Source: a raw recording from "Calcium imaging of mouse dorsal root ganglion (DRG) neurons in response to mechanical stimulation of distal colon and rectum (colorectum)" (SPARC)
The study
The authors image whole dorsal root ganglia (DRG), T12 to S1, still connected by spinal nerves to the colorectum in a chamber with 32–34°C Krebs solution. The colorectum is distended, sheared by flow or perfused with chemicals, to characterise the sensory neurons serving it and map where they lie.

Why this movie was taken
It is one of many recordings across ganglia and mice, collected to find neurons responding to each stimulus. This is the L6 DRG of mouse 20200625 (female, 25.1 weeks, saline group). From the file name, the stimulus is probably graded distension (15 to 60 mmHg); onset times are not recorded. VGLUT2 sensory neurons express GCaMP6f (brighter when calcium rises); widefield. Only a small share of neurons serve the colon. Top: fluorescence, reduced in size. Bottom: same field, aligned, each spot's rise over baseline relative to its surroundings (black none, white 4%), lightly smoothed; it hides field-wide changes, and movement, focus shifts or debris can light it up; rings or crescents when tissue shifts are probably dust. 175 frames, one in 12 of 2100, so brief events can be missed; no time stamps (complete recordings of this series last about 30 to 35 s) and no known scale.

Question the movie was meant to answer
Do any neurons in this ganglion change their calcium signal during the recording, and if so, which and when?

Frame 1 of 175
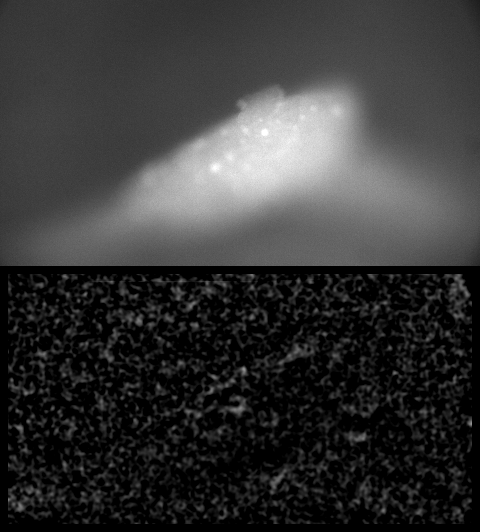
The L6 ganglion holds the cell bodies of sensory neurons whose axons split, one branch running out through the spinal nerve to pelvic targets such as the colorectum and skin, the other toward the spinal cord. When the gut wall stretches, mechanically gated channels in the colonic endings depolarise them. Spikes travel up the axon and, on invading the soma, open voltage-gated calcium channels; GCaMP6f in VGLUT2 neurons reports that calcium entry, rising quickly and decaying more slowly as calcium is cleared. Graded distension, the probable stimulus, should therefore recruit a few scattered somata: low-threshold afferents early, high-threshold ones, probably including nociceptors, only at higher pressures.

At this moment the ganglion appears to be at rest. Its wedge-shaped body glows diffusely, mostly from out-of-focus neurons and tissue, and tapers into what are probably nerve or root. About a dozen somata stand out near the upper flank, two much brighter than the rest. Static brightness may mean more indicator, better focus, higher resting calcium or an unhealthy cell, so it does not identify a responder. The rise-over-baseline map shows only noise and faint streaks, some along the ganglion's edge, which fit slight tissue displacement; no soma-sized spot reports a calcium rise yet.

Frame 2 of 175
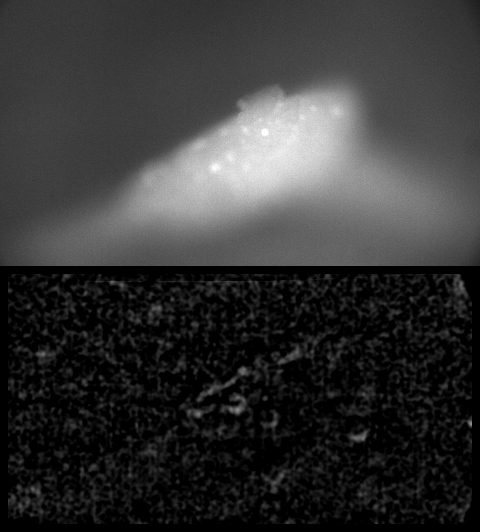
The ganglion's neurons still appear to be at rest: no soma has produced a compact calcium rise, and the two brightest cell bodies keep their baseline glow without lighting up in the rise map. Their steadiness supports the earlier caution that brightness alone does not mark a responder.

What has sharpened is a thin line along the ganglion's upper edge and a few crescents, some over the ganglion and one beyond its lower flank. A firing neuron should fill its round soma with calcium signal, whereas an outline and partial rings fit the tissue shifting slightly, probably past dust in the light path. The movement could come from perfusion flow or from a tug through the attached nerves; these frames cannot tell which, so it is not evidence that distension has begun. Brief firing between sampled frames, or calcium rises too small to clear the noise, also cannot be excluded.

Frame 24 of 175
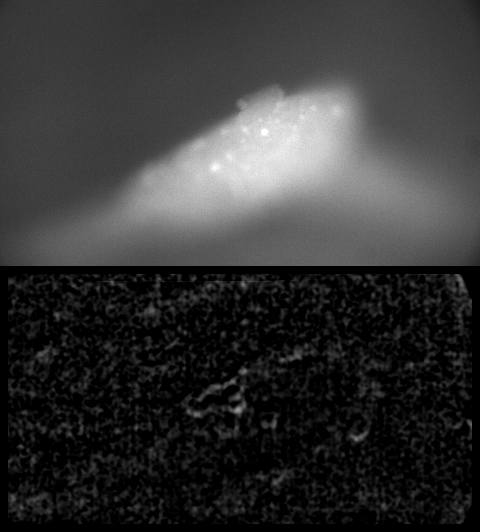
The ganglion's sensory neurons remain quiet over this stretch, roughly four seconds if the recording has the usual length. No soma fills in as a compact spot that rises and then decays, and the two brightest cells hold their glow. Colonic afferents here are therefore probably either not yet stretched enough to fire or firing too sparsely for their somatic calcium to clear the noise. With few L6 neurons serving the colon, there may also be none in focus.

The signal along the ganglion's upper margin strengthens and lengthens early on, then partly fades, while the crescents stay in place, including one outside the ganglion. Calcium entry would be confined to individual somata, so this pattern supports the earlier reading of small tissue movement. Several small somata in the upper half lose about 1% of their contrast around frame 20, as a slight shift in position or focus would produce. Nothing yet dates the start of distension.

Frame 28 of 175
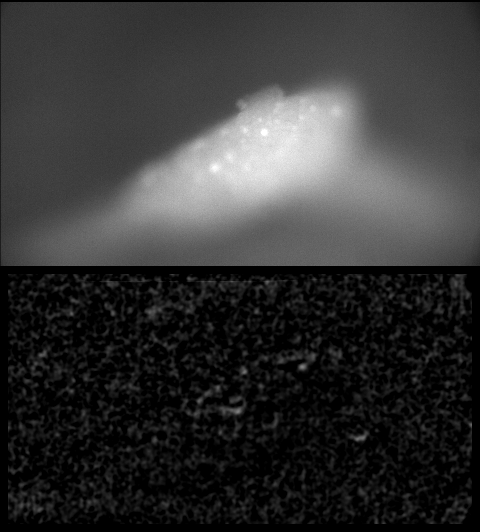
One neuron just inside the ganglion's upper margin, between the tag of tissue and the larger blunt-end soma, may be starting to respond. A compact, soma-sized spot is absent at frame 24, faint by 25 to 26 and clear at 28, a build-up over roughly half a second if the recording has the usual length. That pace would suit GCaMP6f following calcium entry as spikes invade a cell body. It is only a candidate so far, because the spot lies beside the margin streak and a small tissue shift could also produce it. If a soma is firing, the spot should persist or brighten in the same place and then decay smoothly.

A second, weaker rise appears from 26 over the small soma directly above the brightest one. If both are real, two neurons began within a fraction of a second of each other, which would suit a shared drive.

The outline further along the margin weakens, while the crescents persist, so the tissue is moving a little as well. Another small spot, where the tag meets the margin, stays about the same throughout and looks more like an edge effect. The two brightest somata remain steady, and onset of distension still cannot be inferred.

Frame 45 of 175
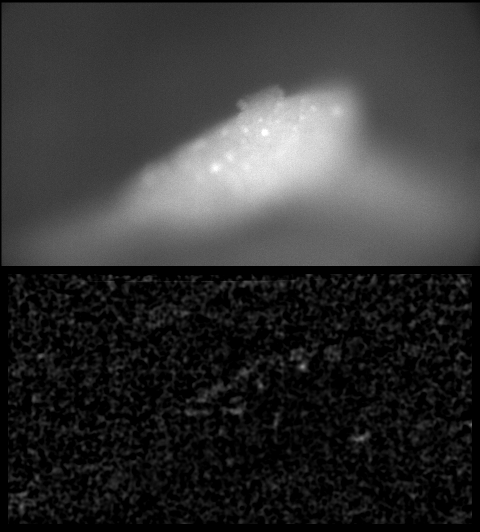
Two neurons now give convincing calcium responses. The candidate just inside the upper margin brightens in place by frame 31, and a second round, soma-sized spot, on the tag of tissue itself, goes from faint at 28 to the strongest signal in the ganglion by 32. That tag cell stays high to about 37, fades by 42 and is gone by 45. The upper-margin cell dims to 40, rises again at 42 to 44 and is still raised at 45, a second burst. Fast filling followed by decay over a second or so fits volleys invading the soma, then calcium clearance.

Against their surroundings these cells brighten by about 3.4% and 4.8%. Single spikes typically give more than 3% in these somata (PMC6513768), so a few spikes would suffice. Neither follows the margin outline or the steady crescents, and most neighbouring somata do not brighten with them, so tissue shift explains them poorly. A third, the small soma above the brightest one, has been weakly raised since 26 and builds slowly to about 41; it remains tentative.

Onsets within about half a second suggest shared drive, plausibly distension recruiting low-threshold afferents, but spontaneous or movement-evoked firing remains possible.

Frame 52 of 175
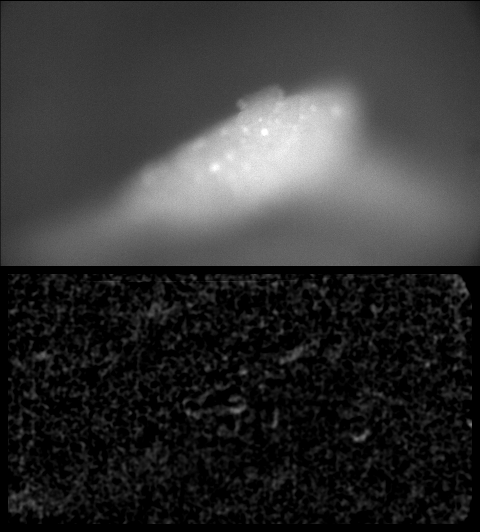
The responding neurons fall quiet. The upper-margin cell's second burst declines from frame 45, halves by about 47 and trails away to near noise by 52, while the tag cell stays silent. A fast fall with a tail of about a second, if the recording has the usual length, fits volleys ending and pumps and buffers clearing calcium; in DRG somata GCaMP6f usually recovers within one to two seconds (PMC6513768).

Hazy patches beside the upper-margin cell also vanish by 47, and the ganglion then shifts: a streak grows along its margin from 49 to 52. Movement may have shaped part of this fall, but the decay began before that streak grew.

The tentative small soma above the brightest one weakens to about 49 and then recovers a little by 51 to 52, so it is not clearly finished. Because that recovery accompanies the shift, position or focus could account for it.

No new soma fills in convincingly. The shift could reflect a tug from the colorectum, but it does not yet date a pressure step.

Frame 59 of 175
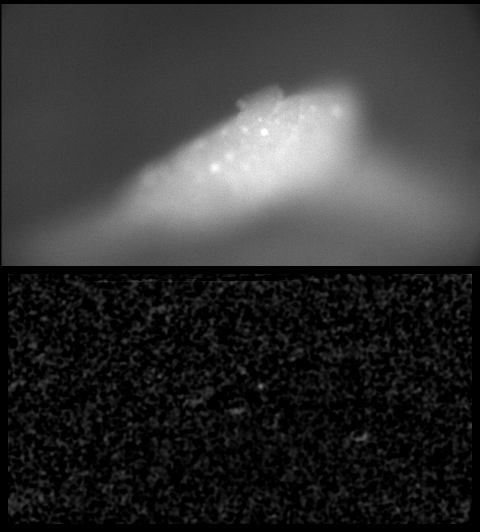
The small neuron directly above the brightest soma, the tentative third cell from earlier, strengthens again. Its spot is weak at frames 52 to 54, builds from 55 and is clearest at 59. It strengthens as the margin streak, outlines and crescents begin to fade, so displacement alone does not explain it easily. Slow growth over about a second, if the recording has the usual length, would fit sparse spikes adding calcium faster than the soma clears it. It remains a candidate, because its rises are slow and focus changes can also brighten a small cell.

The ganglion itself moves: the streak is strong to 55 to 57, then fades sharply by 59. A spot where the tag meets the margin rises and falls with it and is an edge effect. It lies well apart from the responding cell on the tag, which stays quiet here, as does the upper-margin cell. The two brightest somata remain steady, and distension is still undated.

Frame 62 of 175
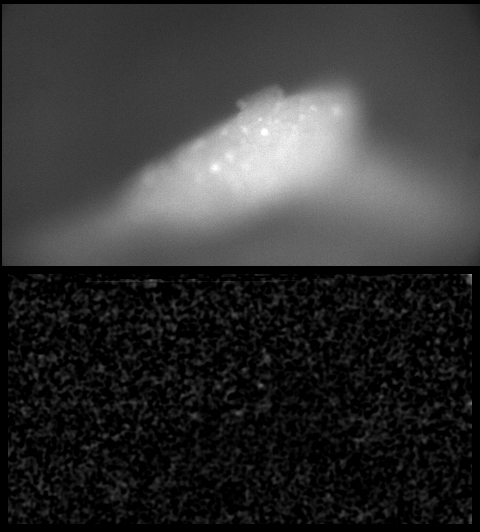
The small neuron above the brightest soma keeps its weak signal, slipping only slightly between frames 60 and 62. Sparse spikes with slow calcium clearance could give this course. The signal outlasts the crescent beyond the lower flank, which drops sharply by 60, and that slightly favours a real response; a small change of focus could still contribute.

The neuron on the tag, silent since about frame 44, begins to brighten again at 61 to 62, still faintly. If this is a new volley, the spot should grow in the same place and then decay.

The crescents that were bright along their lower sides are fading, so the ganglion is moving away from the position it held at first. The upper-margin neuron stays quiet, and no wider group of neurons is recruited.

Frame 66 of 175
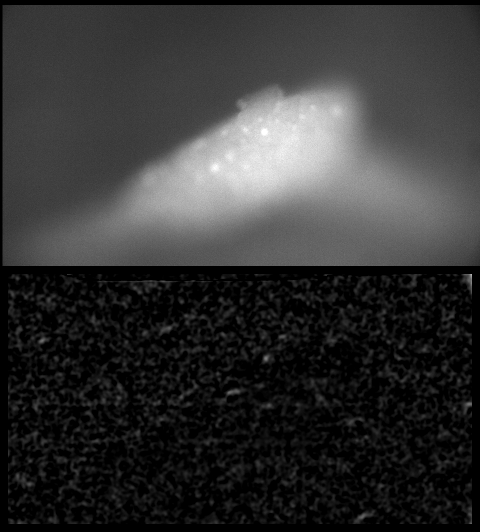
The neuron on the tag of tissue gives a second, weaker calcium response. Its spot, at the same place as the strong early response, builds from frame 62 to a peak at 65 to 66, a rise of about 1.3% against its surroundings. Renewed spikes opening somatic calcium channels would produce this, though the cell fires less, or more slowly, than before.

The ganglion is moving at the same time. Between 64 and 65 short streaks and crescents appear, several over background where no somata lie, and now bright along their upper sides instead of their lower ones. Cells cannot explain those, so the tissue has shifted past dust. Displacement is a weaker explanation for the tag spot, which is compact and repeats the position of the earlier response, but the overlap keeps it short of certain.

The small neuron above the brightest soma is weakening, still faintly raised at 66. The two brightest somata remain steady. The cause of the shift is unknown, and it does not by itself date a pressure step.

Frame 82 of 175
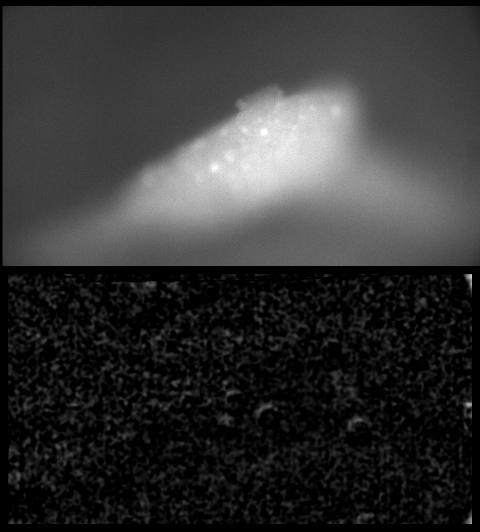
The neuron on the tag ends its second response and the ganglion's other sensory neurons are quiet over this stretch, roughly three seconds if the recording has the usual length. The tag spot weakens at frame 67, stays faint to 69 and is gone by 71, a decay of about a second that suits calcium clearance. The arcs do not fade with it, so a returning position does not explain the fall, which favours a brief volley.

The ganglion has settled into a shifted position. Three arcs, one just below the brightest soma, are present throughout and strengthen somewhat by 77 to 82, all bright along the same upper side. Separate firing cells would fill in as discs with their own timing, so a held shift past dust fits better. The small neuron above the brightest soma loses its signal by 68. A faint haze at the larger blunt-end soma is too diffuse to count as firing. A weak patch beside a mid-ganglion soma at 82 barely exceeds the noise. The two brightest somata stay steady.

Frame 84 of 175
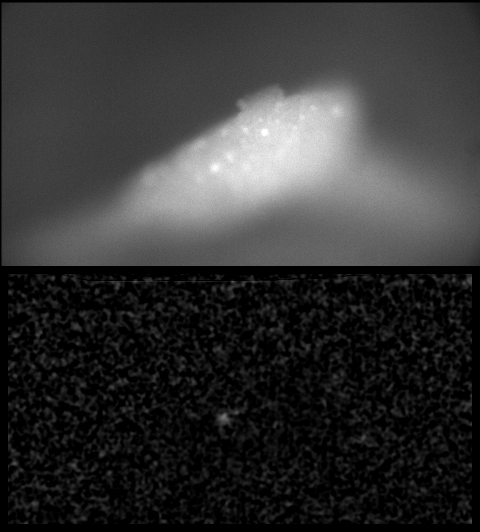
A neuron in the mid-ganglion, between the two brightest somata, is probably starting a calcium response. The weak patch I placed barely above noise at frame 82 now looks like its start: it gains strength in the same place at 83 and is a compact, roughly soma-sized spot at 84. That build-up over about 0.4 s, if the recording has the usual length, would suit GCaMP6f following a volley of spikes that opens voltage-gated calcium channels in the soma.

Over the same frames the three arcs weaken and are almost gone by 84, so this spot runs against the displacement signals instead of with them. The rise is small, however, about 1% against its surroundings and close to what tissue movement alone can give. The ganglion is still shifting, and the spot sits beside a visible soma, so a position or focus change could contribute. Persistence followed by a smooth decay would support firing. With one cell responding, colonic stretch is a possible but unproven cause.

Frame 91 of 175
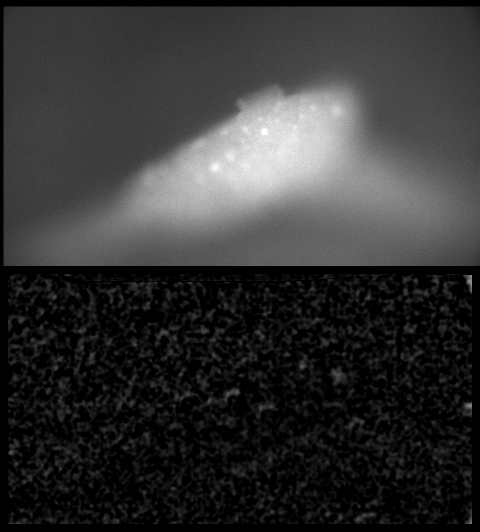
The mid-ganglion neuron's probable calcium response is brief and now less secure. Its spot stays strong through 85 and 86, weakens by 87 and is lost by 89, a fall over roughly half a second if the recording has the usual length. A short volley followed by calcium clearance could do this. However, a small dark-centred ring sits against the spot while it is strongest, and streaks along the upper margin and beyond the blunt end rise at 85 to 87 and fade by 90. I gave displacement too little weight at 84, though firing remains possible.

The upper-margin neuron that fired early in the recording begins to brighten again, in the same place, from frame 89 to 91. This starts just as the ganglion leaves its brief return toward its first position, so a shared cause such as renewed colonic stretch is possible.

The larger blunt-end soma also keeps a faint patch that outlasts those streaks, perhaps slow calcium accumulation. But new arcs appear mid-ganglion at 91 as the tissue shifts, so displacement or defocus could spread this cell's glow. Persistence once the tissue settles would favour firing.

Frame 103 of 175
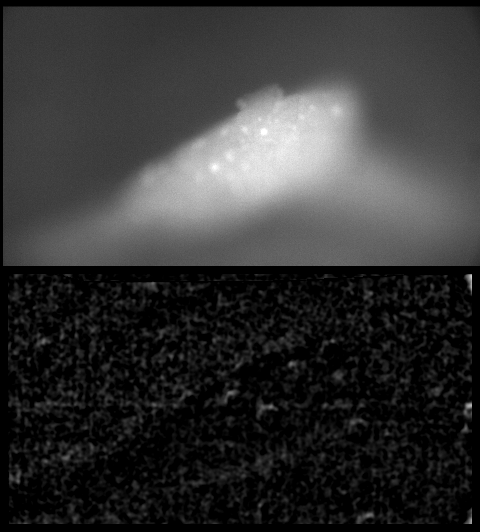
The upper-margin neuron gives a new calcium response, in the same place as its early bursts. Its spot, faint at frame 91, is compact and strongest at 95, then falls through 97 to 99 and is close to noise by 103, a decay of about a second and a half if the recording has the usual length. The rise is about 2.2% against its surroundings. A short volley opening calcium channels in the soma, then clearance, would produce this course. A separate, smaller mark nearer the tag at 101 to 103 is not this cell and is probably an effect of displacement.

The ganglion sits in a shifted position throughout: the arcs are stronger by 93 and persist to 103, as do small marks over background beyond the tissue. Because that position is held while the neuron brightens and fades, displacement explains the response poorly.

The larger soma near the blunt end stays faintly raised but does not build. Its signal persists with the shift and could be displacement, so slow calcium accumulation is unproven. No cohort of neurons is recruited.

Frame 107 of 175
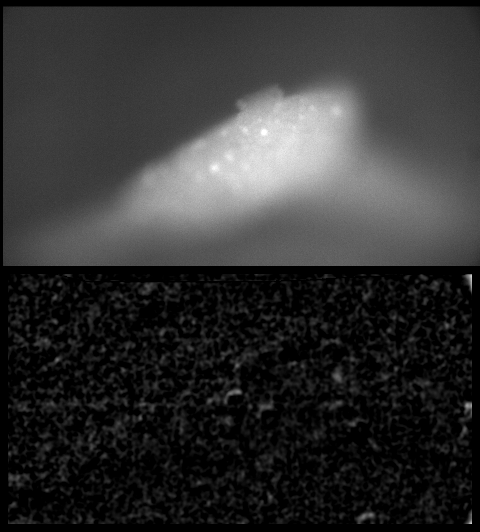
The larger neuron near the ganglion's blunt end brightens a little further, but the evidence that it is firing stays weak. Its patch overlies the soma, stays raised from frame 104 and is clearer at 107, so with the earlier notes it has lasted about three seconds if the recording has the usual length. Sustained low-rate spiking, with calcium entry slightly outpacing clearance, would fit. However, the tissue still holds its shifted position, and a mid-ganglion arc sharpens at 106 to 107 together with the patch.

The whole field, background included, also dims by about 3% at 107. Calcium in neurons cannot change the background, so this is a change in light, and it makes small rises at that moment harder to trust.

The small mark near the tag persists to 106 and is lost at 107; it lies away from the upper-margin neuron and is a doubtful responder. No group of neurons joins in, so distension remains undated.

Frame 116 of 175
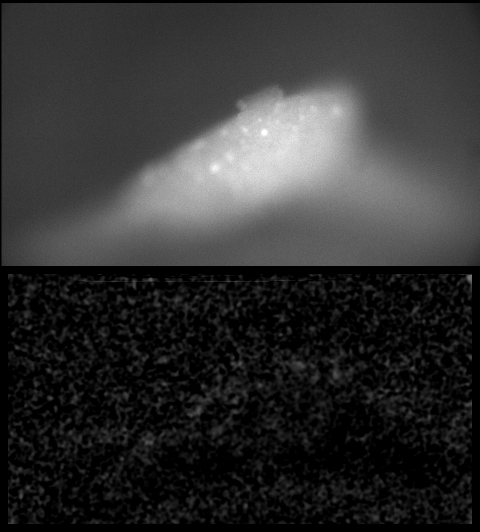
The upper-margin neuron responds again. Its spot appears at frame 111, is compact and strongest at 112 to 113 and weakens by 115, a rise of nearly 2% at the soma that fired earlier. Fast filling and clearing within about a second, if the recording has the usual length, fits a short volley. A dark strip opens along the margin at 113 as the tissue shifts, but the repeated position favours firing.

The larger neuron near the blunt end reaches its strongest signal, then loses about half of it. Its patch is round and centred on the soma, clearest from 109 to 111 and faint at 116. Slowing spikes, with calcium clearance overtaking entry, could produce this. But the mid-ganglion arc strengthens with it and is gone by 116, and the whole field, background included, stays about 4 to 7% dimmer through these frames. This peak is therefore the least secure of the signals here.

The small neuron above the brightest soma is also weakly raised at 111 to 115. No larger group is recruited.

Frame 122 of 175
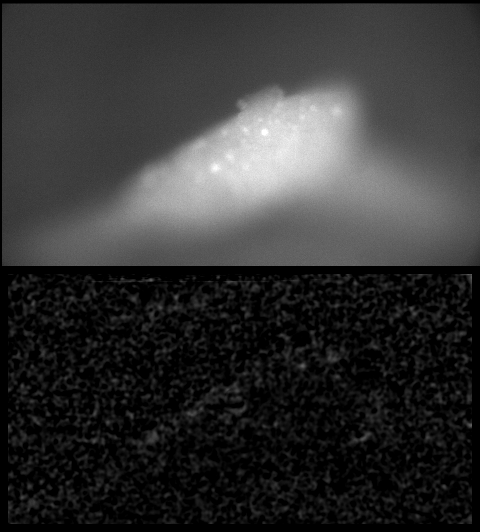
The upper-margin neuron fires once more, giving one of its cleanest calcium responses. From a hazy trace at frame 116, its signal condenses by 117 into a compact spot, peaks at 118, then falls through 119 to 121 and is faint at 122. That is a rise over about 0.4 s and a decay over about 0.8 s if the recording has the usual length, as expected if a short volley opens somatic calcium channels and clearance follows. It is the same soma that brightened at 111 to 113, so one afferent is probably firing in repeated bursts.

The ganglion also shifts back toward its first position: its margin band strengthens at 117 to 118, so displacement may have contributed to the rise. But the band weakens by 120 while the spot remains, and when the band returns at 122 the spot keeps fading. The field is still somewhat dim but recovering by 121 to 122. One cell responding at a time fits sparse colonic innervation, but distension remains unproven.

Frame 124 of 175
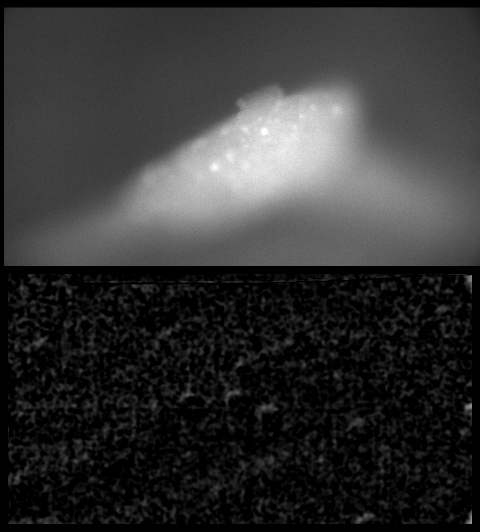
The ganglion shifts again, and none of its neurons gives a new, secure calcium response. The upper-margin neuron, already fading at frame 122, is barely above noise at 123 and 124. That completes a decay of about a second if the recording has the usual length, consistent with calcium clearance after a brief volley, though its last step coincides with movement.

At 123 the margin band is still present, with a faint haze near the larger blunt-end soma. Both weaken at 124, while three arcs appear together, two within the ganglion and one at its upper margin. The mid-ganglion arc at 122 and 123 was bright along its lower side, whereas the new ones are bright along their upper sides, so the tissue has probably reversed direction past dust. The change of the haze with this reversal weakens the case for renewed firing in that soma. The field's brightness is also back to its earlier level. Whether the colorectum tugged on the attached nerves cannot be told.

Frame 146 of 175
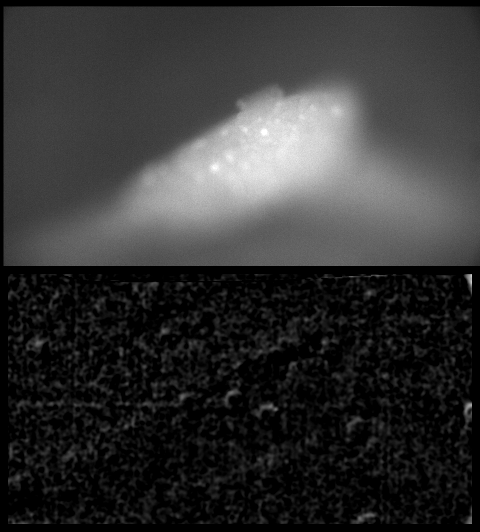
The neuron on the tag gives a third calcium response, while the ganglion's other sensory neurons stay quiet. Its spot is faint at frames 128 to 131, rises to a strong, compact peak at 133 to 134, falls through 136 and is faint at 139, with a smaller second rise at 141 to 143. The first rise is about 3.2% against its surroundings, and it builds and clears within about a second if the recording has the usual length. A short volley followed by calcium clearance, then a weaker one, would produce this.

The arcs that appeared at 124 hold their places and upper-side brightness to 146, alongside marks over background beyond the tissue. The ganglion is therefore holding a shifted position while the tag cell brightens and fades, so displacement explains the response poorly. The upper-margin neuron and the two brightest cells show no clear rise. The larger blunt-end soma stays faintly raised with the held shift, which does not count as firing. No late cohort is recruited, and distension remains undated.

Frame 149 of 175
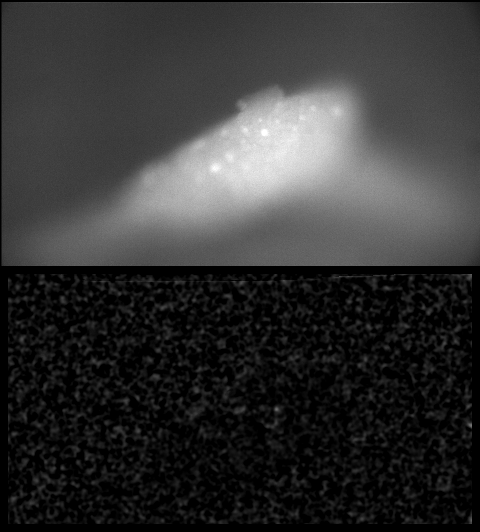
The ganglion settles back toward its first position here, and its sensory neurons are quiet. The arcs held since frame 124 persist to 147, weaken sharply at 148 and are gone by 149, within about 0.4 s if the recording has the usual length. Marks over background beyond the tissue disappear with them. Calcium clearance in separate neurons would not end in step with signals outside the ganglion, so this supports displacement past dust.

The movement now has a rhythm. The ganglion has held a shifted position three times (about 63 to 83, 91 to 115 and 124 to 148), each for about four to five seconds, with returns of little more than a second between; a weaker shift began near 26. The same sequence, within a few frames, appears in three other recordings of this ganglion. It probably marks the pressure steps, which lasted five seconds each in an earlier study using this preparation (PMC6513768), as distension tugs on the attached nerves.

The two brightest cells, the upper-margin neuron and the tag neuron show no calcium rise at 149. A faint point just below the brightest soma was already the bright end of an arc, so it is probably residue, though a weakly active cell is possible if it persists.

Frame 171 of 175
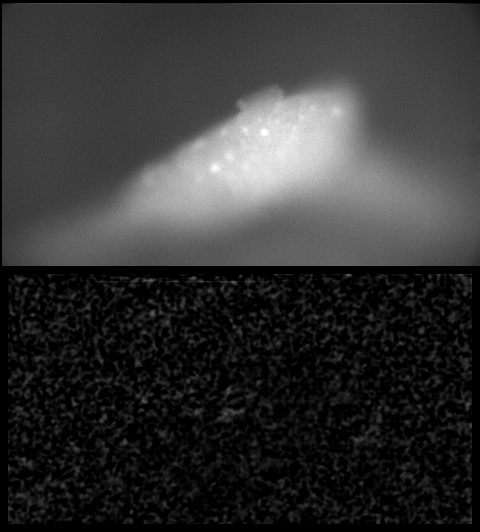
The ganglion's sensory neurons remain quiet almost to the end of the recording. No soma fills with a sustained calcium rise over about four seconds, if the recording has the usual length, so any colonic afferents in focus are probably silent or firing below detection. If the held shifts were pressure steps, the colon is probably relaxed by now, and silence is what resting afferents should show.

Small tissue movements resume instead. By frame 153 a crescent appears just beyond the ganglion's lower flank, with short streaks in the mid-ganglion. The crescent weakens and returns through 167, bright along its lower side, opposite to the arcs held until 147, as it was before the shifts began. The tissue is therefore probably near its first position past dust.

The point below the brightest soma is lost by 153, which favours residue over a weakly active cell. A faint, uneven patch among the mid-ganglion somata at 171 barely exceeds noise and follows the earlier streaks, so it is not a secure response.

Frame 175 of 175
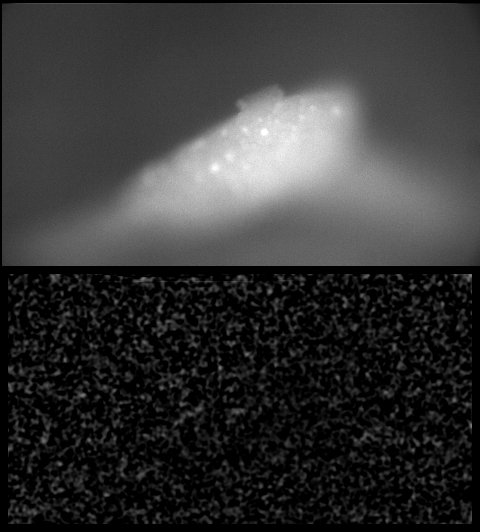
The ganglion's sensory neurons end the recording quiet, with no soma filling in as a calcium rise. The faint mid-ganglion patch at 171 becomes a small dark-centred ring with streaks by 172 to 174, and the ring is lost at 175. A firing soma should fill its centre, so tissue shift past dust fits better. A tiny spot below the larger blunt-end soma at 173 to 174 barely clears the noise and does not last. The grainier final map probably reflects less averaging at the recording's end.

Over the whole movie, two neurons responded repeatedly. The upper-margin neuron was active at about 25 to 50, 89 to 103, 111 to 114 and 117 to 122, and the tag neuron at 28 to 43, 62 to 70 and 132 to 143. The small neuron above the brightest soma (26 to 67) is a likely but slower responder. The mid-ganglion cell (81 to 88) is uncertain, and the blunt-end soma's signal follows the tissue's position too closely to count. The first responses began as the first tissue shift did, so distension is a plausible drive, but without pressure timing this is not proven.

